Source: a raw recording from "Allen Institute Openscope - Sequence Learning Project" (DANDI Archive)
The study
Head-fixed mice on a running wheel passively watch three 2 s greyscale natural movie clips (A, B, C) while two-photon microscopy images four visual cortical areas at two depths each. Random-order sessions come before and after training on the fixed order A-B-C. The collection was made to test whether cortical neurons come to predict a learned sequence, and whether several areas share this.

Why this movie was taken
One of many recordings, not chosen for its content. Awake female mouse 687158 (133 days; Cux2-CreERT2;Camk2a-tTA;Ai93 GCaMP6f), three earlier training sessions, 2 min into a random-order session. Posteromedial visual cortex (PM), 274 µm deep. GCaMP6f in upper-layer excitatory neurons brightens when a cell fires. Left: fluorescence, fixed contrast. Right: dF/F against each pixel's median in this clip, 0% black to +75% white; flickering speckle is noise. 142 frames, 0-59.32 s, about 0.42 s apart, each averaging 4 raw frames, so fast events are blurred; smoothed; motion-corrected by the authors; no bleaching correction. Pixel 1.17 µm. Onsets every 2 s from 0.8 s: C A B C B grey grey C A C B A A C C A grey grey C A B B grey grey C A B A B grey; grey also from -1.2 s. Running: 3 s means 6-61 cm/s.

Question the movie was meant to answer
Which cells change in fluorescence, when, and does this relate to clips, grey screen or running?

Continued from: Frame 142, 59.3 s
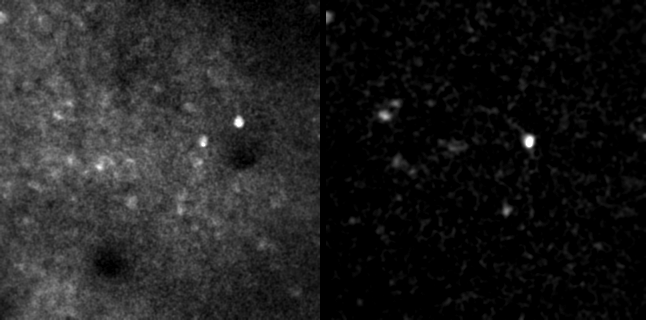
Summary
Upper-layer excitatory neurons in PM fire in brief, sparse bursts. Spikes admit calcium, GCaMP6f brightens the soma, and the signal usually fades within about a second, or persists when spiking probably continues. Few cells are intense at once, but the clip shapes which ones. A neuron left of the steady soma fired 1.2-1.7 s into five of eight A clips (24.4, 26.5, 32.0, 52.2, 56.4 s), and another 0.7-0.9 s into five of eight (23.6, 25.7, 39.5, 51.7, 55.5 s). A cell below the lower vessel fired 1.0-1.4 s into five of eight C clips (8.0, 16.0, 20.2, 27.8, 29.9 s). All three missed some presentations and changed in strength; the second also fired in C at 16.4 s. On average about ten sites were raised in C, six to eight in A and B, and five in grey. The diffuse signal also rose in broad waves, highest at 32.8, 37.9 and 49.2 s. The late-C group of 8.8 s did not return as a group. Grey did not silence PM: cells fired at 11.4, 13.9, 35.8 and 46.3-48.8 s.

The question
Largely answered for clips and grey, partly for running. Each clip's pattern across cells and time, compared with the other presentations, identified the clip in 18 of 23 cases, against about 8 with shuffled labels; the same comparison gave 18 of 19 in a session where this mouse stood still. The strongest single-cell locks also exceed shuffled labels. Many bursts remain unexplained by any stimulus. Running, known as 3 s means, did not track the diffuse signal or the number of active cells, and the stretch with most active cells, 27-33 s, came at only 6-9 cm/s. In other work, PM neurons' activity often falls as running speed rises (PMC8967903). Faster links to speed, and arousal, cannot be judged. Random order without a pre-training comparison cannot test sequence prediction.

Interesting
First, neurons keep their moment in a clip while their strength varies or fails. In V1, movie responses were likewise brief episodes, stable in time but unstable in gain over weeks (PMC8397750). Here the variation appears within a minute; adaptation, arousal or synaptic noise could cause it. Confidence is moderate to high for the timing, low for the cause. All trials of the session, sorted by pupil size and preceding clip, would test this.

Second, a small elongated process brightens in all three 4 s grey periods (11.4-13.5, 34.1-37.0 and 46.3-48.0 s), fading early in the next C, and in no clip otherwise. It could be a dendrite of a neuron suppressed by patterned input or driven by a blank screen. A neuron right of the lower vessel was also high late in grey at 35.8 and 46.3-48.8 s and faded during C, but it fired in B too. Confidence is moderate for the process, low for the neuron. More grey-to-clip trials and a stack tracing the process to its soma would help.

Third, dendrites become visible with intense somatic bursts at 41.7 and 46.3 s. Back-propagating spikes may carry calcium into them, though local dendritic events are possible. Confidence is moderate. Faster imaging of single branches would show whether soma or dendrite leads.

